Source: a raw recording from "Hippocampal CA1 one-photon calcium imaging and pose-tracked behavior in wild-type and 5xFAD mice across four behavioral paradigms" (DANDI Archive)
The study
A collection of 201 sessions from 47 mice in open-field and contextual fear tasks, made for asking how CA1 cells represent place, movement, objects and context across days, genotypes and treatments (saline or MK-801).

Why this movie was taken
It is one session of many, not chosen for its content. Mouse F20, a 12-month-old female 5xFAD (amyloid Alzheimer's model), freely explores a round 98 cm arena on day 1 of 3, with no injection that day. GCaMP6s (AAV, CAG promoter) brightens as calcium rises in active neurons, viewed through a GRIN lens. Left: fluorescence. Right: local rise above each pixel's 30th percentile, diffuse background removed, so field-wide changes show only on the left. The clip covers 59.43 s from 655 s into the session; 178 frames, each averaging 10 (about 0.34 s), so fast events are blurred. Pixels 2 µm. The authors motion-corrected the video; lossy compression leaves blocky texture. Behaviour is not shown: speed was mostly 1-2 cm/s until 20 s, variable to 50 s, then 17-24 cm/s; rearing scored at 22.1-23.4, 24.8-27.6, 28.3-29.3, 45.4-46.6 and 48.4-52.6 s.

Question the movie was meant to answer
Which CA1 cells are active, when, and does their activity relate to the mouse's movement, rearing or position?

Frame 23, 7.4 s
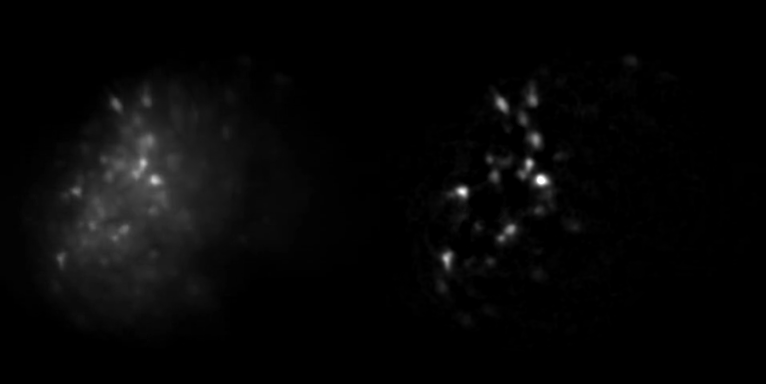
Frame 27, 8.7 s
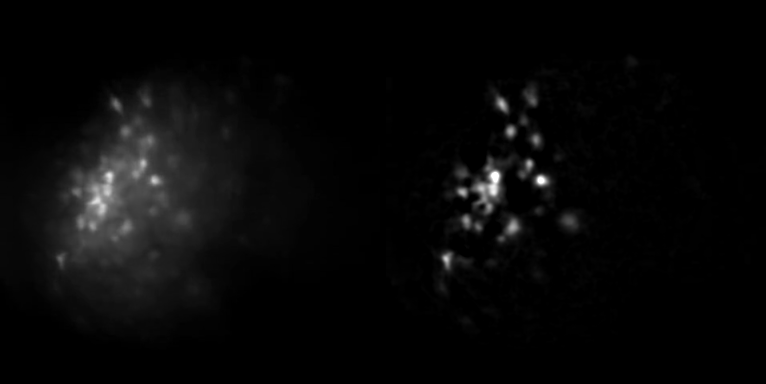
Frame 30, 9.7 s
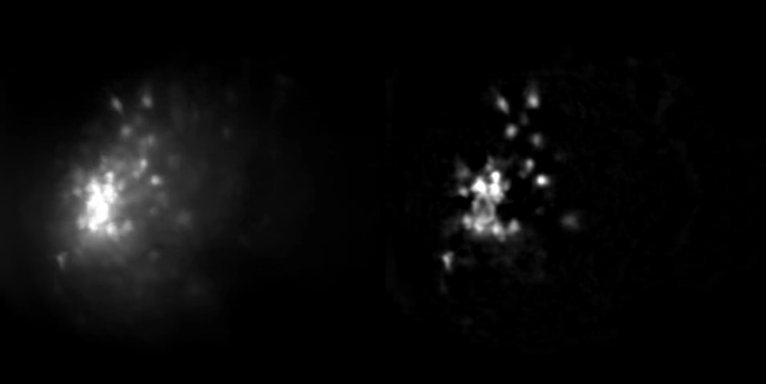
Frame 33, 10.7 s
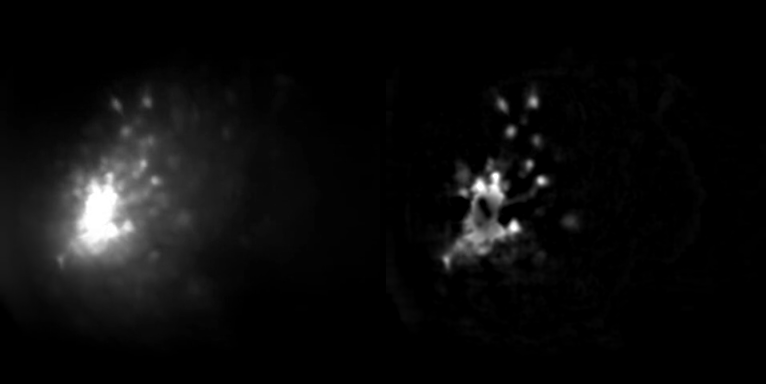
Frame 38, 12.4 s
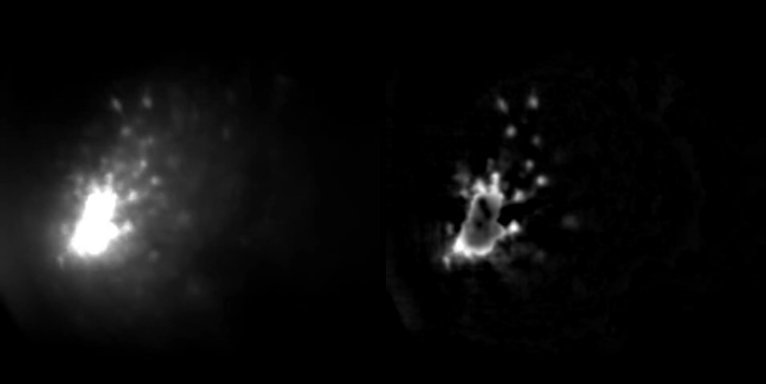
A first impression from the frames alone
A confined calcium surge ignites from one cell, spreads along one side, then stalls. Frames: one cell leads at 7.7 s, touching neighbours follow, the raw core clips by about 9.7 s, the lower margin extends to about 12.4 s, and the patch then recedes without invading the field. The mouse is nearly still. Independent place cells or one ripple fit poorly because neighbours rise together for seconds. Inference: an expression-related local calcium wave, focal 5xFAD hyperexcitability, or both. The background does not predict it, and it could contaminate place-cell analysis of this session.

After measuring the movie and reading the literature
Local calcium waves in CA1, likely virus side-effect
In three of six one-minute recordings, from two Alzheimer's-model mice and one normal mouse, patches of neighbouring hippocampal cells lit up together and the glow crept slowly onward before fading, much like a published side-effect of delivering a calcium sensor by high-dose virus, although that cause was not tested here.

What could not be tested comes first: sensor expression, electrical activity and time since injection are unavailable, so the cause is inferred from resemblance.

The surge itself is real. A dense CA1 patch brightens from 7.4 s, its raw core clips from 9.0 s, and the bright area grows downward until about 12.4 s, then fades over some 15 s without filling the field. Clipping and scattered light could mimic spreading, so each wave was compared with a simulated patch of fixed shape that only brightens and clips. In 5 of 5 waves the growth centre moves faster than its simulation: 10-24 against 0.5-8.4 um/s. One of these has no clipped pixels. Averaging ten frames blurs onsets but cannot create a drift lasting seconds, and image shift is at most 0.5 px.

The spread is not a clean cell-to-cell front. One fixed pattern explains 86-98% of the unsaturated rise; cell order follows distance only moderately (rho 0.55, n=20; an earlier, flawed test gave 0.14). Nearby cells flashed before or with the supposed leader, so ignition from one cell is not established.

The five waves come from 3 of 6 one-minute clips and 3 of 5 mice: three in F20 and one in F01 (both 5xFAD), and one, the widest, in wild-type F37. Amyloid is therefore not required. No wave was detected in the other three clips; an injected copy at half strength was found in all three and at quarter strength in two, but a weak wave at one tenth would be missed. Numbers are far too small to compare genotypes. In F20, waves occur while still, walking and running, so stillness is not needed.

The nearest known result is the aberrant hippocampal Ca2+ microwave after AAV sensor delivery (PMC11265795): 200-300 um, 5-25 um/s, plateau-like, dependent on titre, in wild-type and disease-model mice. Growth-centre speeds here fit; thresholded edges (25-32 um/s) run faster, and three of five diameters are smaller, two of them truncated. The record gives AAV-DJ-CAG-GCaMP6s at about 1x10^13 vg/ml, a titre flagged in that paper, though with a synapsin promoter. I put an expression-related microwave at about 80%, focal epileptiform activity of other origin at 10%, and amyloid alone at 6%.

The record does not mention such waves, and no source article was found. What remains new is a CAG, one-photon, freely moving example of a known kind. Because neighbouring cells brighten together for seconds, these epochs could distort place and movement measures (inference); users should look for and mask them.

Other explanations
1. 5xFAD focal hyperexcitability as the sole cause: about 6%. For: 4 of 5 waves are in 5xFAD mice, 3 of them in one animal. Against: wild-type F37 has the largest (304 um); 5xFAD F08 has none. A modulating effect on rate is untested.
2. Focal epileptiform or spreading-depolarisation-like event of other origin (lens damage, gliosis): about 10%. For: slow, intense, and no LFP to exclude it; it could act in wild type too. Against: confined, recurs at other sites within a minute, and the F20 mouse later runs at 17-24 cm/s.
3. Co-active place cells, ripple or other behavioural coding: about 3%. Against: touching cells rise for seconds; in F20 waves occur at about 1 cm/s (8-12 s), 4-9 cm/s (28-34 s) and 18-24 cm/s (55-59 s), so stillness is not needed. Position was not tested.
4. Motion, illumination, clipping, compression or scatter alone: about 1%. Against: drift <=0.5 px, one wave with no clipped pixels, 5 of 5 beat the simulation.

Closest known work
PMC11265795 (eLife 2024, aberrant hippocampal Ca2+ microwaves; opened) is the nearest. Same: AAV GCaMP6s in mouse CA1 at about 1x10^13 vg/ml, confined slow plateau-like waves recruiting neighbours, wild-type and disease-model mice (one row in PV-Cre::APPswe/PS1dE9), warning that place-cell activity may be obscured. Differs: synapsin promoter, two-photon. Left as new: five wave examples with a CAG/AAV-DJ vector under a one-photon miniscope in freely moving 12-13-month-old mice; the paper already says other promoters may do it.
PMC12405281 (5xFAD miniscope CA1, fear conditioning; opened by keyword): same region and model, synapsin GCaMP6f; the passages read discuss network synchrony, no travelling waves found in them.
PMC4770289 (kainate epileptiform flashes in CA1; abstract only): large-scale flashes after a convulsant, unlike these.
PMC9723144 (APP/PS1 hyperactivity by state; abstract only): hyperactivity, no travelling patch in the abstract.

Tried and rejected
- Cell-order test with contaminated baseline gave no order; later baseline and automatic peaks gave moderate order. Both reported.
- Plane-wave speed of 74 um/s (R2 0.33) rejected as a poor fit.
- The 0-11.8 s component merges scattered separate cells (starting extent 216 um), so it is not counted as a wave.
- Rank-1 test does not favour travel strongly: one pattern explains 86-98%.
- Motion and illumination rejected.
- The dark hole in the right panel fits clipping plus background subtraction (inference); the right panel was not used for measurement.

